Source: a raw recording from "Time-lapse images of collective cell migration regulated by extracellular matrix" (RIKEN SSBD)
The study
The authors seed human bronchial epithelial (NHBE) or MDCK cells sparsely or as stencil-shaped patches and film them to test how extracellular matrix affects collective migration. Across the collection, conditions include a printed fibronectin zone or none, a Matrigel cover or none, and Matrigel locally carved with magnetic beads.

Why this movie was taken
It is the local matrix-manipulation condition. Primary NHBE cells were seeded as a circular patch on a glass-bottom dish under half-diluted Matrigel (a basement-membrane gel) holding 5 µm magnetic beads. Before imaging, a magnet dragged the beads back and forth 10-20 times to carve the gel beside the patch, then moved most away. Jagged dark material right and lower right is inferred to be remaining beads; the exact carved area is not recorded. Round black objects in early frames are probably air bubbles. Single-panel greyscale phase contrast, no fluorescent marker, 4x objective, 5.66 µm per pixel (field 3623 x 2718 µm). 500 frames, 10 min apart (every second recorded frame), 0 to 83 h 10 min; delay after seeding is unknown. No stimulus during recording is documented. Fixed contrast, gamma 0.8.

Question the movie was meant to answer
How do the patch's outline and cells change over time, and does behaviour differ between the side beside the carved gel and the other sides?

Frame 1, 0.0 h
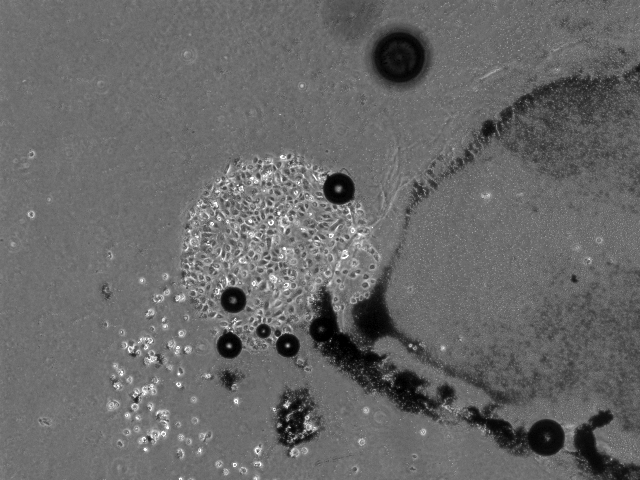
Primary bronchial epithelial cells, which in culture largely resemble the airway's basal progenitors, form a disc-shaped colony about 1.1 mm across on glass under a Matrigel cover. Such cells normally hold neighbours through cadherin junctions and grip matrix through integrins. Actin-driven protrusions pull them forward, so a free edge can advance as a sheet or as strands led by a few cells. Matrigel, rich in laminin and collagen IV, can offer adhesion and signals, but it can also confine cells mechanically. By carving the gel beside the patch, the experiment asks whether a local change in matrix steers the collective.

At this point the colony has attached but shows no directed outgrowth. Most cells are spread, polygonal or short spindles, in a crowded mosaic, and the outline still follows the stencil without extended fingers. The side facing the bead deposits already differs: beyond a crease-like line, rounder cells sit sparsely in a small lobe. Dragging probably disturbed cells or gel there, although uneven seeding could also explain it. The bead-lined arc and nearby creases suggest a disrupted gel boundary, but do not map the carved zone. Bright, round, scattered cells outside the colony are probably poorly attached or dying; one frame cannot show which.

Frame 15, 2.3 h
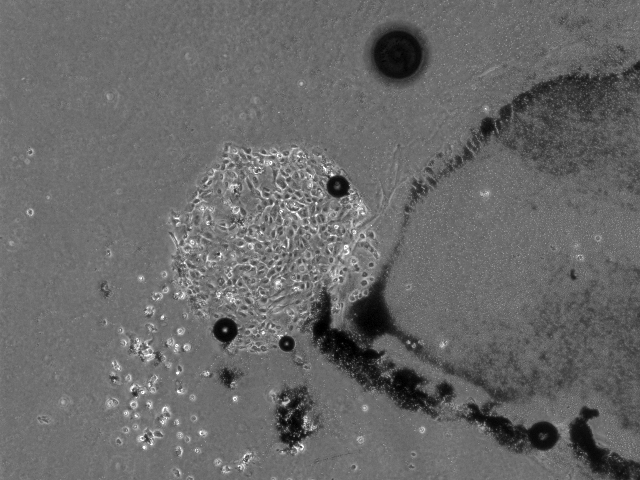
The colony is switching from a static mosaic to a motile collective that spreads and begins to stream at once. The free edge has moved out roughly 50-70 µm on the sides away from the beads, and the stencil's smooth arc is breaking into blunt corners where small groups of cells lead. Inside, many polygonal cells have become spindles, clearly from about 1.2 h, and neighbours line up in short streams, including beside the bead deposit. These interior cells already drift toward the bead side, at about 9 µm/h on average and 17 µm/h in the half nearest it. This suggests that cells are polarising and coordinating through their junctions while protrusions pull against glass or gel. Relief of crowding probably contributes, and Matrigel contact may too; the frames cannot separate them.

The sparse lobe facing the bead arc barely advances, and its cells stay rounder. So the front shows no early bias toward the manipulated side, although the cells behind it do. Damaged cells or a physical barrier could be holding that front back, and the stream's direction may be chance. Outside the colony, scattered cells remain round and some gather into clumps, so they are still not spreading.

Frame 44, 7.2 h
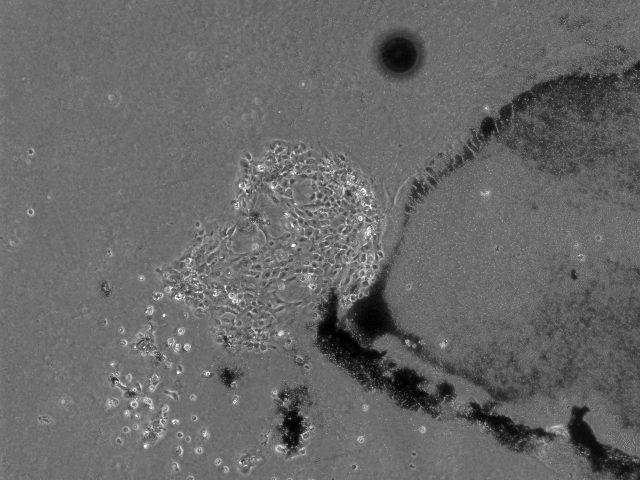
The colony is now streaming almost as one body toward the bead side. Most of the sheet moves that way at about 20 µm/h, close to 30 µm/h in the half beside the beads and half that in the other, so neighbours share a direction, probably through junctional coupling and aligned polarity. The rear of this stream leaves the flank opposite the beads and reverses the outward spread there, while a separate group pushes roughly 100 µm toward the scattered cells. A notch opens between them from about 4 h and reaches over 250 µm inward.

Rounded pale areas, bounded by curved cells, appear inside from about 3 h. They are probably gaps or very thinly spread cells, torn where the streams diverge and actomyosin pulling locally outweighs cohesion and grip. Fine strands radiating from a dark clump that moves inward with the cells fit such tension, but could be stretched cells or matrix.

Meanwhile the sparse lobe facing the bead arc fills with tightly packed cells and gains a smooth edge. Cells crowd in behind a front that advances little, so they may be meeting a barrier; the bead line itself has not moved.

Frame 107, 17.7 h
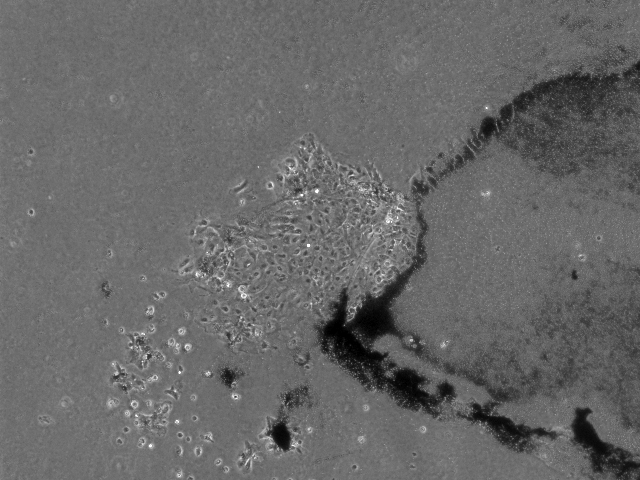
The colony now presses on the bead-lined boundary until its stream stalls. The sheet keeps moving that way at about 20 µm/h until about 11 h, then slows almost to a stop by 17 h. Its front advances roughly 200 µm and reaches the bead line around 10 h. The line stays still until then, and only afterward does the stretch beside the cells bow outward by roughly 100-200 µm and thicken, while the line farther up stays put. This timing favours cells pushing or wedging aside loosened gel and sweeping beads together over gel relaxing by itself. My earlier barrier yields, but the bowing slows after about 14 h, suggesting growing resistance.

The upper flank opposite meanwhile draws in by over 200 µm, leaving a pointed tip and a taut, concave edge, and the colony's covered area shrinks by about a tenth. Inside, cells spread across the pale gaps by about 16 h, forming a more even mosaic of polygonal cells; cohesion now outweighs tearing. One or two elongated cells lie outside the retreating edge.

Some outlying clumps send out star-like protrusions, and a bead deposit bordered by cells compacts, probably by traction. So not all those cells were dying.

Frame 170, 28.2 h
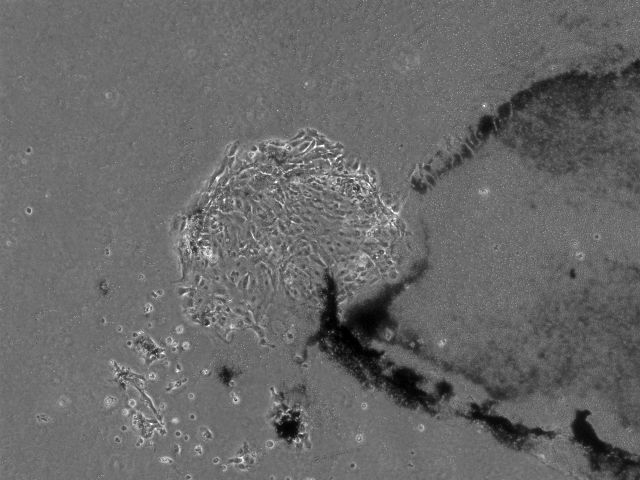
The whole sheet reverses: from about 18 h its cells stream back toward the flank it had abandoned, at roughly 14 µm/h on average. The concave edge fills by about 23 h and bulges outward by 28 h, an advance of roughly 250-300 µm, more than streaming alone would give, so cells also spread there. Interior cells change from polygons back to spindles in aligned streams, while many rim cells lie parallel to the edge. Probably they are coupling their movement and sharing tension along the rim, which would help round the colony; crawling along the edge could also align them.

On the bead side, the front lags behind the interior: it withdraws about 100 µm only from around 23 h, leaving the bead arc behind as it blurs and fades. Bead-side cells are therefore probably drawn off by the reversed stream, although loss of grip on lifted or loosened gel could help. My earlier directional bias was transient. A bead spike extends roughly 100 µm farther into the colony, consistent with traction on beads or attached gel.

Outside, two surviving clumps become linked by an elongated cellular strand from about 25 h, so these cells too can reach and pull together.

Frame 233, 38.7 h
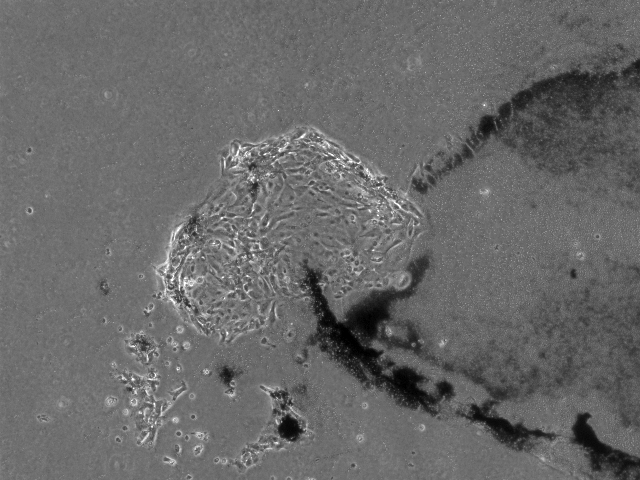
The colony stays cohesive while its retreat from the beads turns into a slow rotation, so the rounding I expected gives way to two lobes. Cells beside the beads move toward the upper rim while those on the opposite flank move toward the outliers, about 1° per hour after 32 h. In other epithelia, freely growing colonies can rotate as a body with elongated edge cells (PMC9943890). The flank opposite the beads is still convex at about 33 h. Its cells then gather toward either end, leaving thin, stretched cells along a shallow concave edge. Diverging groups, with actomyosin tension along the rim, probably cause this second retreat.

The lobe nearest the outlying cells pushes out roughly 100 µm. A gap bounded by one arched cell appears there around 33 h and closes by 37 h as neighbours fill in. On the bead side the front regains about 80-100 µm, mostly between 32 and 37 h, then stalls at the bead arc. Cells along that upper rim align into a dense band, probably bearing shared tension.

The bead spike's tip bends over 100 µm toward the growing lobe, supporting traction. Outside, the earlier strand is lost by 30 h, but cells at the compacted bead ball extend to a neighbouring clump by 38.7 h.

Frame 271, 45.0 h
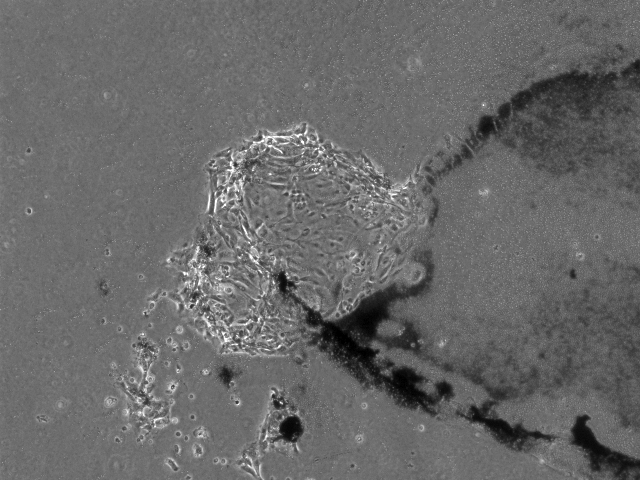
The colony is sorting into a dense, tense rim around a thinly spread interior while it goes on turning, now at about 1.5° per hour. In the larger lobe, elongated cells gather along the upper rim and, from about 43 h, into an inner band running from the opposite flank to the bead spike, while the cells they surround stay flat and widely spaced. Probably neighbours coupled by junctions align along lines of actomyosin tension, though this circulation shows that crawling along one another could also build the band.

The upper lobe swings roughly 80 µm outward and narrows the flank's concavity to a notch. The lower lobe streams toward its base at about 16 µm/h: it draws in about 80-100 µm on its outer side and advances a similar distance there, so it shifts rather than grows. A few cells extend from it toward the outlying clumps from about 42 h.

The bead spike's tip is dragged roughly 150 µm farther and pinches into a clump where the band meets it, strengthening the case for traction. On the manipulated side, a corner of the rim reaches the stationary beads farther up the arc by about 41 h and holds there, suggesting renewed grip rather than breakout.

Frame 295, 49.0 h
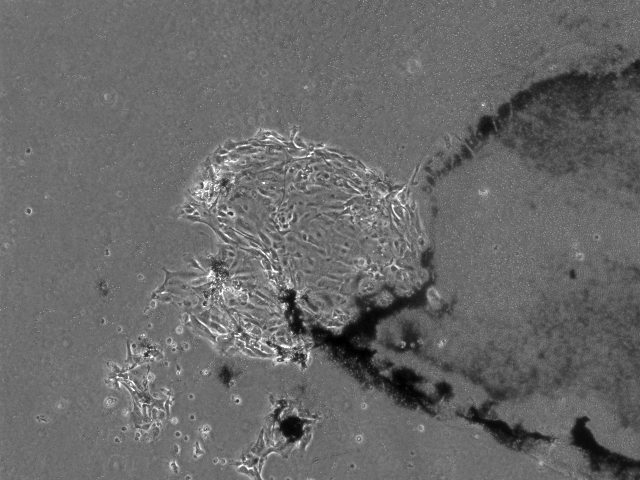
The colony now turns as one body faster than at any time so far, about 2° per hour, with cells moving at roughly 27 µm/h. By about 47 h, the upper lobe sweeps roughly 150 µm outward and round toward the lower lobe, carrying a small bead clump along, while the lower lobe streams on toward the bead wedge. The notch between them reopens to about 200 µm deep, edged by the inner band's long, parallel cells. Streaming along the band explains this alignment directly; tension carried through junctions and actomyosin probably adds to it. In the lower lobe, cells splay around a second bead clump drawn inward and send spikes toward the outliers, as if it were a traction focus.

On the manipulated side, this circulation delivers cells against the bead wedge. The lower front advances roughly 100 µm over it, squeezing it into a narrow band, mostly after 47.7 h, as the bead spike swings upright. Rounder cells line this edge, so crowding from behind probably helps push loosened gel or beads. My "grip rather than breakout" was too static: the barrier yields locally, although no cells stream beyond it. Inside, the sheet holds together, and a gap near 47 h closes within an hour.

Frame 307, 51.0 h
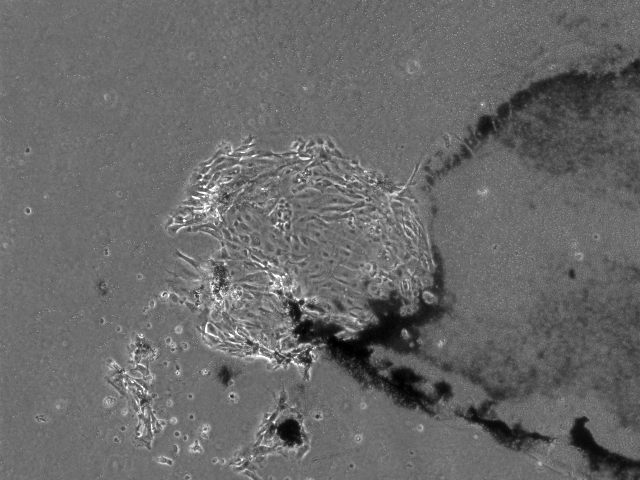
The turning colony now streams together, at about 20 µm/h, from its upper rim and far flank toward the lower rim and bead wedge. From about 50 h, cells along the top turn from lying parallel to the edge to pointing outward, and the rim sinks roughly 80-100 µm between two raised corners. Probably the stream draws cells inward past a few that still grip, though a local fall in shared rim tension would look similar. The inner band breaks into shorter, less aligned cells, so the order it showed was transient.

The upper lobe's tip curls roughly 90 µm farther toward the lower lobe, whose outer side draws in about 80-100 µm, leaving spindles reaching into the narrowed notch.

On the manipulated side, the corner bulges about 50 µm and the bead wedge spreads into the pale pocket behind it. This supports cells carried by the stream pushing loosened gel or beads, but they still do not stream beyond. Outside, the larger clump pulls into a narrow, aligned strand.

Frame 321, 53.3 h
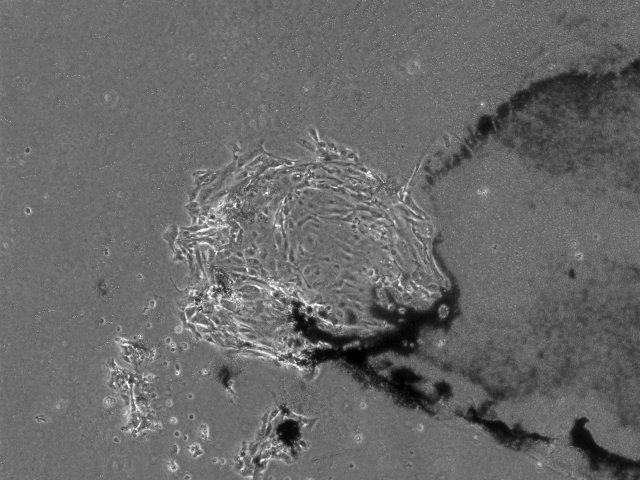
The colony heals the split between its two lobes as cells of the upper flank stream down into it, at about 20 µm/h, while the bead-side cells press on against the manipulated boundary. Spindles reach across the notch and cells fill it between about 52.2 and 53.0 h, leaving a shallow dent. The lower lobe also spreads outward roughly 100 µm beside it. Renewed contacts probably restore junctional coupling, although the frames cannot show junctions. The rotation itself has almost ceased.

The upper rim away from the beads, the source of this stream, draws in about 80-100 µm. Its edge becomes smooth arcs hanging between pointed cells, a shape typical of contractile edges held at a few grips, so tension probably persists between fewer anchors. Inside, a compact cell cluster stretches into a strand by about 52.5 h, joining a curved band around flat, widely spaced cells.

On the manipulated side, the corner moves out about 80-100 µm, and a round body among the beads is displaced with it by a similar distance. The wedge is reshaped into an arc around the cells. This strengthens the case that they push loosened gel or beads, still without streaming beyond.

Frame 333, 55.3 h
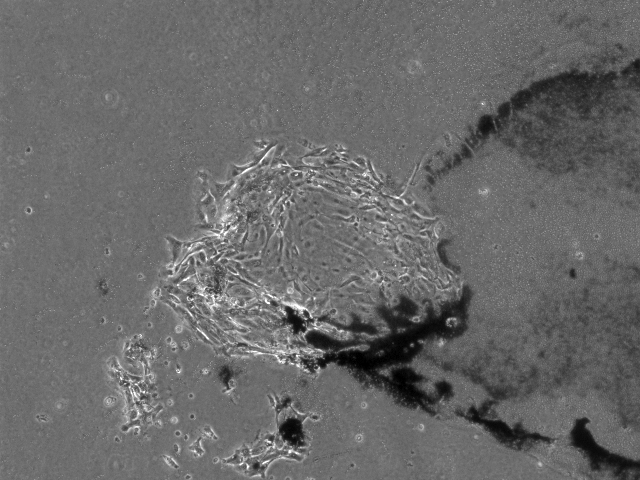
The colony is shifting its cells from the upper flank into the lower lobe, which sharpens into a wedge pointing toward the outliers. Upper-flank cells draw in roughly 100-150 µm, leaving a few spindles outside, while the lobe's outer tip advances about 100 µm beside a straight edge of long, parallel cells. The two lobes stay joined, so the healing holds. Rim tension shared across the join probably pulls the weakly gripping flank inward, though active crawling toward the wedge would look similar.

On the manipulated side, the rim hangs in a smooth concave arc by about 54.3 h, then becomes jagged as pointed cells reach into a gap opening in the bead border by 55.3 h. This qualifies my "still without streaming beyond": cells now breach the border locally, but only at its edge. The wedge and its round body move roughly 60-70 µm outward, and its inner loop breaks into branches. The old spike's tip clump also separates from the wedge, probably through opposing traction on beads or attached gel.

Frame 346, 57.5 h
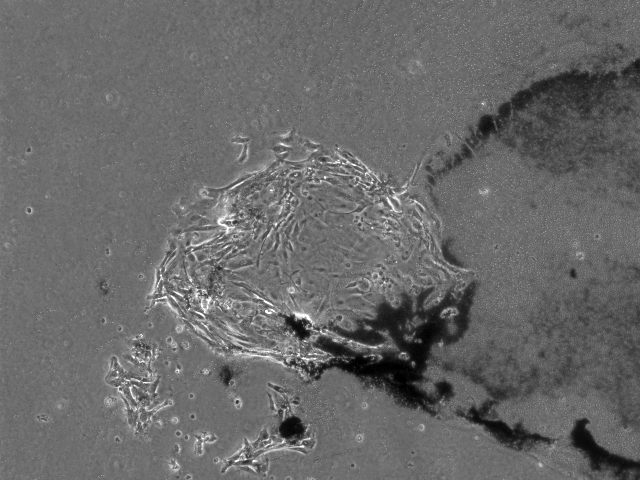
The colony is rounding up as a rim-tensed sheet, and its join between the lobes is now broad. Thin, elongated cells spread across the remaining dent, so the wedge I described blunts into a convex front. The upper flank keeps drawing in, and by about 57 h long cells line it in a taut edge. At least one branched cell stands free outside by 56.8 h, with other spindles still tethered nearby. Probably coupled rim cells contract past cells whose matrix grip outlasts their contacts with neighbours, although active departure would look similar.

On the manipulated side, the bead wedge broadens and splits into dark branches from about 56.3 h, with cells lying between them. They are probably working into loosened gel as well as shoving it, though cells above or below the beads cannot be excluded. Above the wedge, the jagged breach I noted becomes a concave arc and its corner reaches roughly 60 µm farther out. That breach has therefore not become a stream; cells still gain ground there as a tethered collective.

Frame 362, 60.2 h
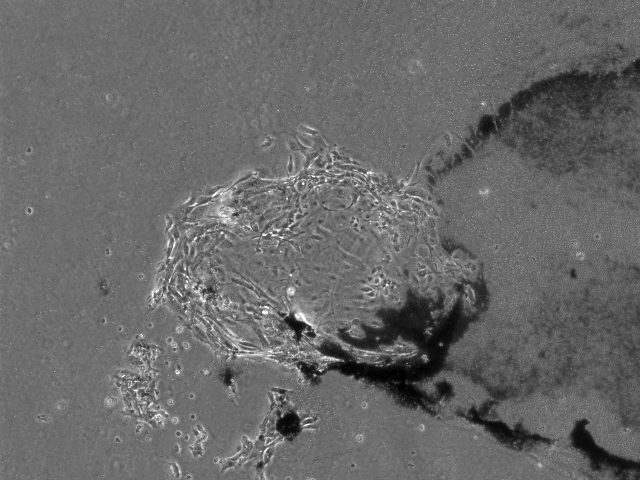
The colony is pushing its manipulated side outward as a blunt lobe while its upper flank keeps contracting. From about 59 h, the tapered corner at the bead border broadens as cells fill in behind it. An oval, probably cellular body among the beads moves roughly 150 µm along with this advance, and the bead margin shifts about 80 µm. The branches I described merge and reshape into an inner mass and a smoother outer arc, with cells occupying the space between. This favours collective pushing and clearing of loosened gel over separate invading strands, although bead clustering by traction would look similar. The bead arc still encloses the cells.

The upper flank draws in roughly 80-100 µm, leaving a few cells as a short projection at the top. They stay near the sheet, so they look more like anchored stragglers than a departing group. Inside, one stream gathers into a tight star-like knot by 59.3 h and then spreads into a cross-band, probably redistributing tension, while flat cells still span the centre.

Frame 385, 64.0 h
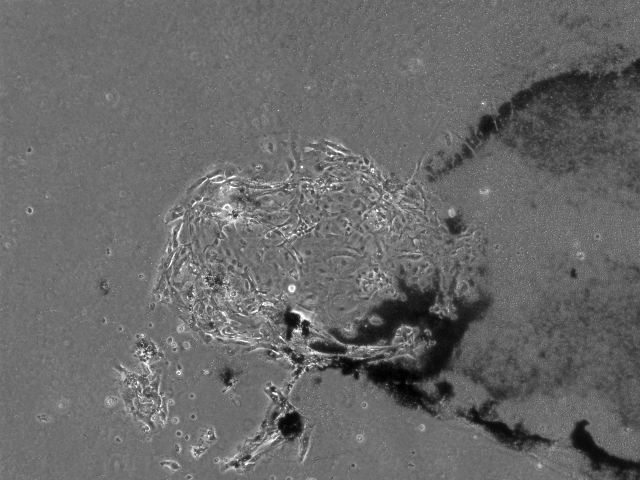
The colony relaxes its ordered rim on the side toward the outliers and forms a tether to one of their clumps. Long, parallel cells along that lower flank give way to shorter, less aligned ones, mostly after 61.5 h, while spindles spread into part of the flat interior. Tension along this rim has probably fallen, or cells have turned to crawl inward. A short projection appears from the lower rim at about 62.7 h and becomes a thin strand reaching the bead-ball clump by 64.0 h. Cells on both sides may be pulling, possibly along stretched matrix.

On the manipulated side, cells fill the shoulder above the bead mass, and a bead clump separates there around 62 h. The upper lobe now meets bead-free gel, so my statement that the arc encloses the cells no longer holds. Yet its outermost front barely advances. Spindles instead point down into the bead mass, and the lower strand ends in a star-like cell cluster, suggesting local clearing of loosened gel rather than escape.

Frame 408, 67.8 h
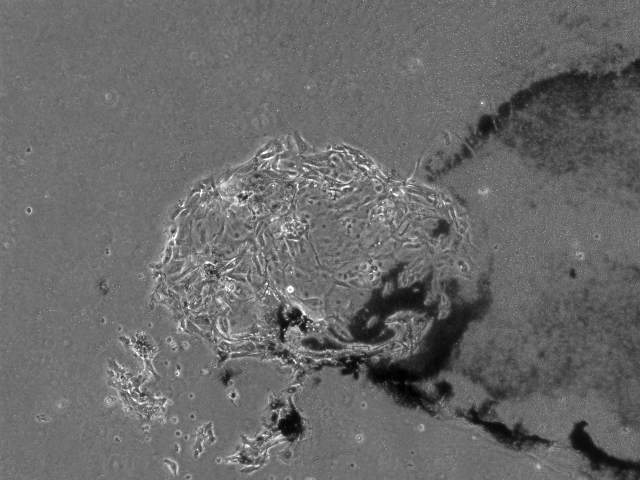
The colony is closing the dent in its upper flank as cells stream toward the top, at about 8-10 µm/h, and regains a rounded, tense outline. Cells at the shoulder nearest the dent turn outward by 66 h and bridge it between about 66.5 and 67.8 h, meeting the cells at the top. This supply from behind, crawling into free space and shared rim tension probably all contribute, so the long contraction there is again reversible. Long spindles also gather into an inner stream from the lower bead clump toward a star-like cluster, leaving broad, flat cells on its other side.

On the manipulated side, the star-like group I described spreads into a curved band of cells, separating the inner bead mass from the outer arc. This supports local clearing of loosened gel. Above it, the front splits in behaviour: the upper corner pushes out roughly 140 µm, while from about 66-67 h the edge below it withdraws roughly 60-80 µm, carrying a bead clump inward, as rim cells lengthen between them. Contraction probably outweighs grip only along that lower stretch, so entry into bead-free gel lasts in one place and fails in another.

The tether to the outlying clump persists, but its bead ball barely moves, so net pull is small.

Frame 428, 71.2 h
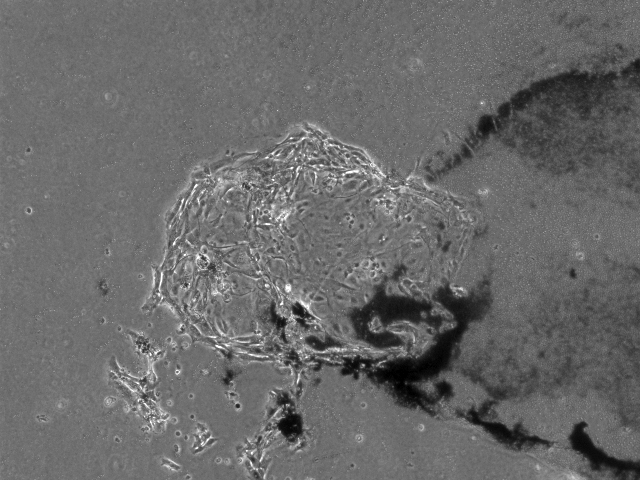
The colony is reinforcing its outer cable-like rim and drawing it taut between a few grips, while the interior thins. Cells keep streaming toward the top, fastest in the core at about 16 µm/h near 68 h, and from about 69.5 h they converge into a peak reaching roughly 60 µm outward, flanked by straight runs of long, edge-parallel cells. So the peak is probably fed by this stream as well as held by a strong grip. Toward the outliers, the jagged rim smooths and draws in, leaving a short projection behind. Probably actomyosin tension is shared through junctions and resisted where matrix grip is strong; crawling along the edge could also align the cells. Inside, spindles stay in the inner stream while neighbouring cells spread flat over a widening area.

On the manipulated side, the upper corner advances another 60-80 µm by 70 h while the edge below it stays drawn in, and the enclosed bead clump breaks up after that. Below, cells bunch into a narrow hook and the inner bead mass rejoins the outer arc. The clearing I described was therefore partly reversible, probably because beads shift with cell traction. The tether thins to a few loosely connected cells around 69-70 h and is a strand again by 70.7 h.

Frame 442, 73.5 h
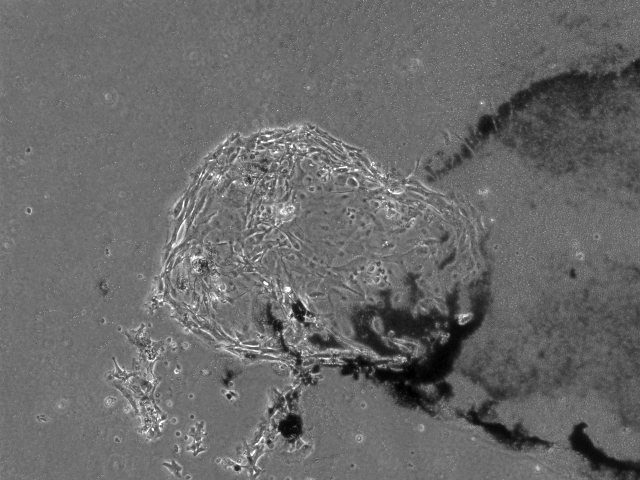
The colony is smoothing its outline again as a rim-tensed sheet, now by filling the shoulder beside the peak at the top. There cells advance roughly 100 µm, mostly after 72 h, turning the peak into a blunt dome. Long, parallel cells then line the flank from this shoulder down toward the outliers. The projection left behind on that flank sharpens by 72 h and shortens afterward, probably because its grip yields to rim contraction. The shoulder's advance also needs crawling, since contraction alone would pull it inward.

On the manipulated side, the upper lobe broadens by about 40-60 µm as cells elongate into a smooth curved rim, with beads gathered along its lower edge. The hook inside the bead mass breaks up by about 72.3 h, leaving an isolated rounded body and cells near the lower rim. So these cells are not forming a lasting invasive strand, although beads may hide connections. A bright, probably cellular body shifts roughly 150 µm along the bead arc. Inside, the flat centre persists; the tether holds without moving its bead ball.

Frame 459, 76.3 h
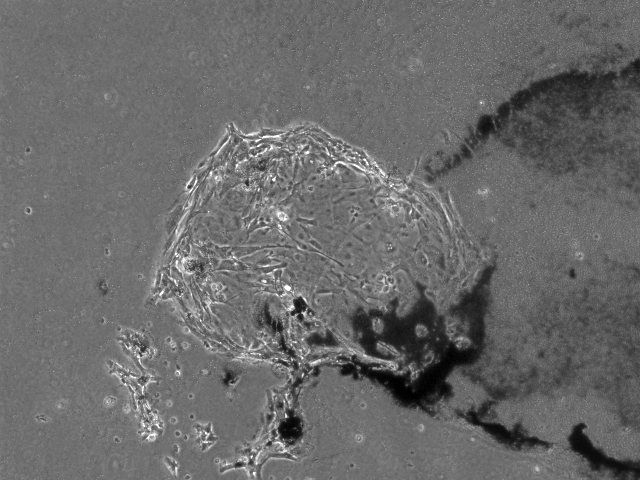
The rim is pulling taut again between a few anchored corners. At the top, the blunt dome becomes a peak reaching roughly 50-60 µm outward, and the flank from there toward the outliers straightens as cells line up along it. This fits actomyosin tension suspended between strong grips, so the dome was only a passing stage.

On the manipulated side, upper-lobe cells lengthen into tight parallel bands and draw in roughly 80-100 µm, mostly after 74.5 h, while the corner at the bead mass holds or edges outward. Beads lying inside the rim merge with the main mass, probably swept along by traction. A flat, rounded cell front presses into that mass, but two oval bodies within it look isolated, so local entry still brings no invading stream.

Inside, from about 75 h, long spindles reach from the flank facing the outliers into the flat centre, perhaps redistributing load. The tether's far cells splay into a fork, probably seeking new grip, yet its bead ball stays put.

